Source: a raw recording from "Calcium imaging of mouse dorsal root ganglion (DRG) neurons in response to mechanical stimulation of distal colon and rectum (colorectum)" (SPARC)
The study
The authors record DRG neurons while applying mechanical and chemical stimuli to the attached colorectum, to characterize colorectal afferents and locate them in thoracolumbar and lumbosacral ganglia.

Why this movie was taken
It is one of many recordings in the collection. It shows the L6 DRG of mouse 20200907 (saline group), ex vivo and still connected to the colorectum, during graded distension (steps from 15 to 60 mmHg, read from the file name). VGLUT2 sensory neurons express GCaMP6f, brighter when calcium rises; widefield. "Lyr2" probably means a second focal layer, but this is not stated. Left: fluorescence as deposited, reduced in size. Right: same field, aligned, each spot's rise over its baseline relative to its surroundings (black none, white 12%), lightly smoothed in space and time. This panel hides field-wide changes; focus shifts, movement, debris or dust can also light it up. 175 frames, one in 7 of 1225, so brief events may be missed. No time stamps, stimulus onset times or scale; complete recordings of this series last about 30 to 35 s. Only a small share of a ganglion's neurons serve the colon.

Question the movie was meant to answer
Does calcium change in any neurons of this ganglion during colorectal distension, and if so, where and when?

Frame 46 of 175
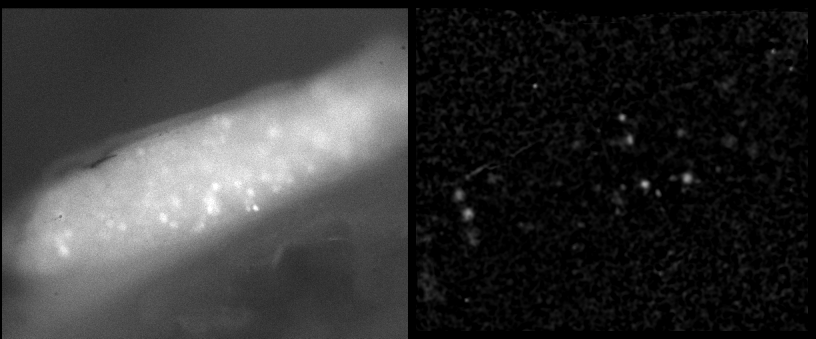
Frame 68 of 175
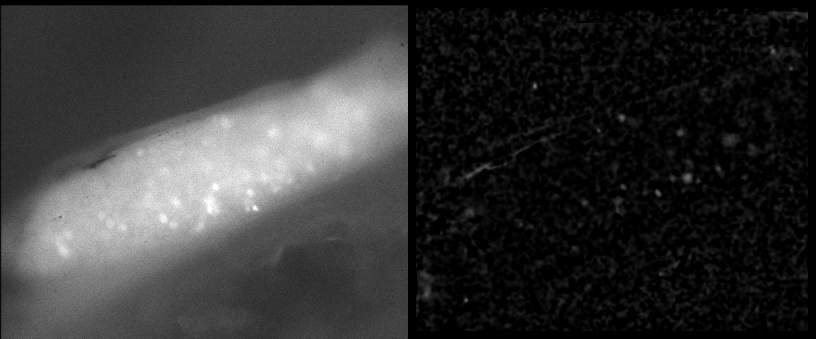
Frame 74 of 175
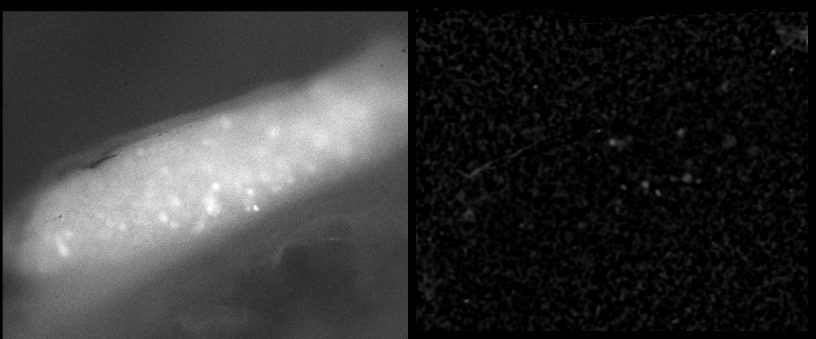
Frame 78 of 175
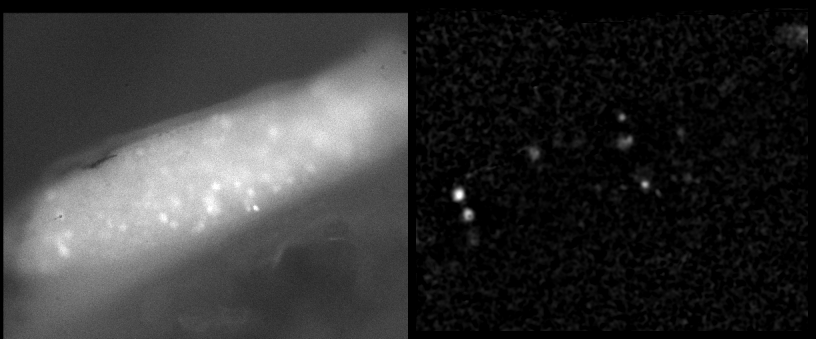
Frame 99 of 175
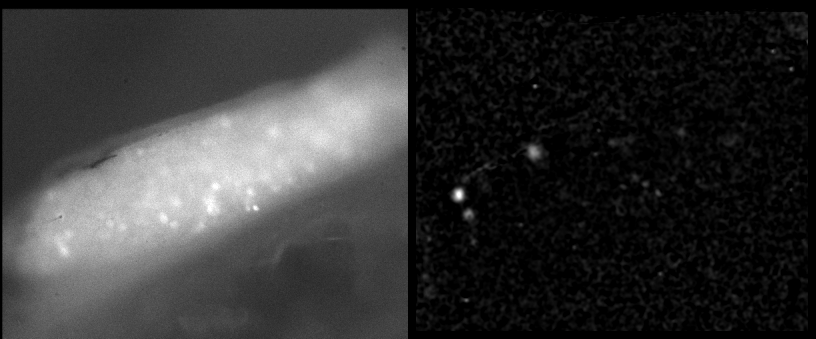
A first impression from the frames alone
A neuron sustained in pulls two and three goes silent in the largest pull and fires after it is released. Seen: this soma holds calcium through pull two (clear at frames 50-60) and pull three (78-97). It is absent at frames 110-131 while its immediate neighbour is at the display limit, then reappears at 133-147 (clear at 135) as that neighbour falls. The speck over it stays sharp and the rise is local, so focus loss is an unlikely cause. Established: strong drive can block spikes by depolarization, and spikes can fail to invade a DRG soma at the axon's branch point. Inference: overdrive block in the ending or at the branch point with rebound, a true off-response, or an ending mechanically unloaded at the highest stretch. Monotonic pressure coding does not predict it, and a soma-based census would misclass this cell as unresponsive at high pressure.

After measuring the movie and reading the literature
A gut neuron silenced by the strongest stretch
One gut-sensing nerve cell, very probably the same cell in two recordings of one mouse ganglion, responded to medium stretches of the colon, was nearly silent through the last and strongest stretch, and became active again about half a second after the stretch was let go.

What could not be tested: pressure, axon firing and random step order were not recorded, so the cause stays open. What is seen is one cell in one mouse, in 2 of 2 recordings where it could be found.

Sensory neurons of the gut wall are usually described as firing as much or more as pressure rises. In the main movie the tissue shifts in four stages of about 24 frames, matching the source protocol of four 5-second steps. Cell B, at the left end of the ganglion, rises weakly in step one and clearly in steps two and three (+7.3%, +7.5%). In step four it is nearly at rest (+0.5%), while neighbour A keeps 88% of its step-three response. Two to three frames after release, as A falls, B climbs again by 3.5% and fades by frame 150.

Lyr1, another recording of the ganglion, shows the same pair doing it again: +8.8%, +12.5%, +0.05%, then +8.2% after release. In both movies B's rebound is the largest in the ganglion. The microscope can record two planes at once, but the shared camera pattern at zero offset, different motion and different responses of A make two separate trials very probable.

Counts narrow the claim. Of the cells responding in step three, the full pattern is found in 1 of 5 in the main movie, 1 of 4 in Lyr1 (very probably the same cell) and 0 of 2 in two other movies. Silence in step four by itself is not special: 2 of 5 and 2 of 4 nearly vanish, and most weaken. The rebound sets B apart.

Artefacts explain little. The speck lies over B only in the main movie. Had B only left focus, it should have returned at full brightness when the tissue snapped back; instead it climbed (7.3 and 9.4 standard errors). A wide aperture finds no blurred light. Against this, central sharpness drops in step four and B's later fade follows the settling tissue.

The interpretation is partly supported. Spike failure under strong drive fits the silence and rebound, but the burst it predicts at the start of step four is not significant, and I withdraw my first impression of one. Changed geometry or muscle tension fits almost as well. Fatigue could explain silence, not the rebound. Order and size cannot be separated.

The source paper's classes assume response continues at 60 mmHg; its example traces could not be seen. The nearest opened paper, a bladder preprint, notes rare spontaneously firing afferents inhibited by noxious stimuli; what is left as new is mid-range activation and firing after release. Searches were limited to open papers. The deciding test is the largest step alone, from rest and in random order, while recording the axon.

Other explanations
1. Changed geometry or unloading of the ending at the largest stretch, or muscle contraction on release driving it (about 0.35). For: same pattern; the delay would suit muscle. Against: nothing decisive; wall length and pressure not recorded.
2. Adaptation or fatigue after the earlier steps, plus a separate off-response (about 0.15). For: steps always ascend; all 5 main-movie pull-3 responders are weaker in pull 4, and 2 of 5 nearly vanish. Against: B went from silent to active within about 0.5 s of release with no rest, in both recordings.
3. Defocus or movement hides B in pull 4 and its return reveals it (about 0.05). For: sharpness in the centre falls (main 0.0472 to 0.0437 from pull 3 to pull 4; Lyr1 0.0373 to 0.0343), and B amplitude correlates with the slowly settling tissue shift after release (0.49, 0.46). Against: centre sharpness does not recover after release (0.0443, 0.0345); B climbs for several frames after the main snap-back (7.3 and 9.4 SE), whereas a hidden decaying signal would be brightest at once; a 9 px aperture reads rest in pull 4 (main 0.9743 against 0.9741; Lyr1 0.9629 against 0.9635); left-end sharpness holds.
4. Speck artefact (under 0.02): no speck over B in Lyr1.
5. The two movies are the two simultaneous planes of one trial (about 0.05): this two-camera setup could do that. Against: same fixed camera pattern at zero offset, different motion traces (max 27 against 23 px), different pull-1 response of A. If true, the repeat would be 1 event, not 2.
6. Stray light from A: B and A move in opposite directions after release.

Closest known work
Nearest opened: PMC13254814 (bladder preprint, passages): an occasional class that fires constitutively and is inhibited by noxious stimuli. Same: inhibition at high pressure. Left as new here: activation by middle steps and firing after release, in a colorectal cell.
PMC7991386 (opened, passages): same rig and steps; its distension classes all include a response at 60 mmHg.
PMC6513768 (opened, passages): 791 colorectal afferents, same four classes; nothing matching in passages read.
PMC6288476 (opened, passages; review): muscular afferents are wide dynamic range, mesenteric ones rapidly adapting; no non-monotonic or off class in passages read.
PMC3791392 (opened, passages): calcium imaging of stretch-activated endings in mouse colon; no matching finding.
PMC4686302 and PMC12444853 (abstracts only): spike failure at the branch point and gating in the ganglion, mechanism leads.

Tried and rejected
Focus loss, movement, speck and bleed from the neighbour, each tested and found poor. Simultaneous-plane duplication found unlikely. Onset bump at pull 4: looked real by eye, not significant when tested, withdrawn. The template fit in the main movie is noisy because of the speck and does not itself resolve the rebound or silence there (0.06 in both); the disk/ring trace does. T13 (86,178) passes the off test (z 6) but is only the slow decay of a cell active throughout pull 4. Dots such as (127,84) in Lyr3 look like fixed dust. Identity of C and D between the two movies is unproven (trace correlations -0.22, 0.26), so they are not used as replicates.
Processing: measurements use the deposited fluorescence, not the enhanced panel. Frame thinning can hide brief spikes in pull 4 but cannot create a rise lasting about 15 frames; ring division could create opposite changes only if the surround changed, and plain-tissue rings stay within about 1%.

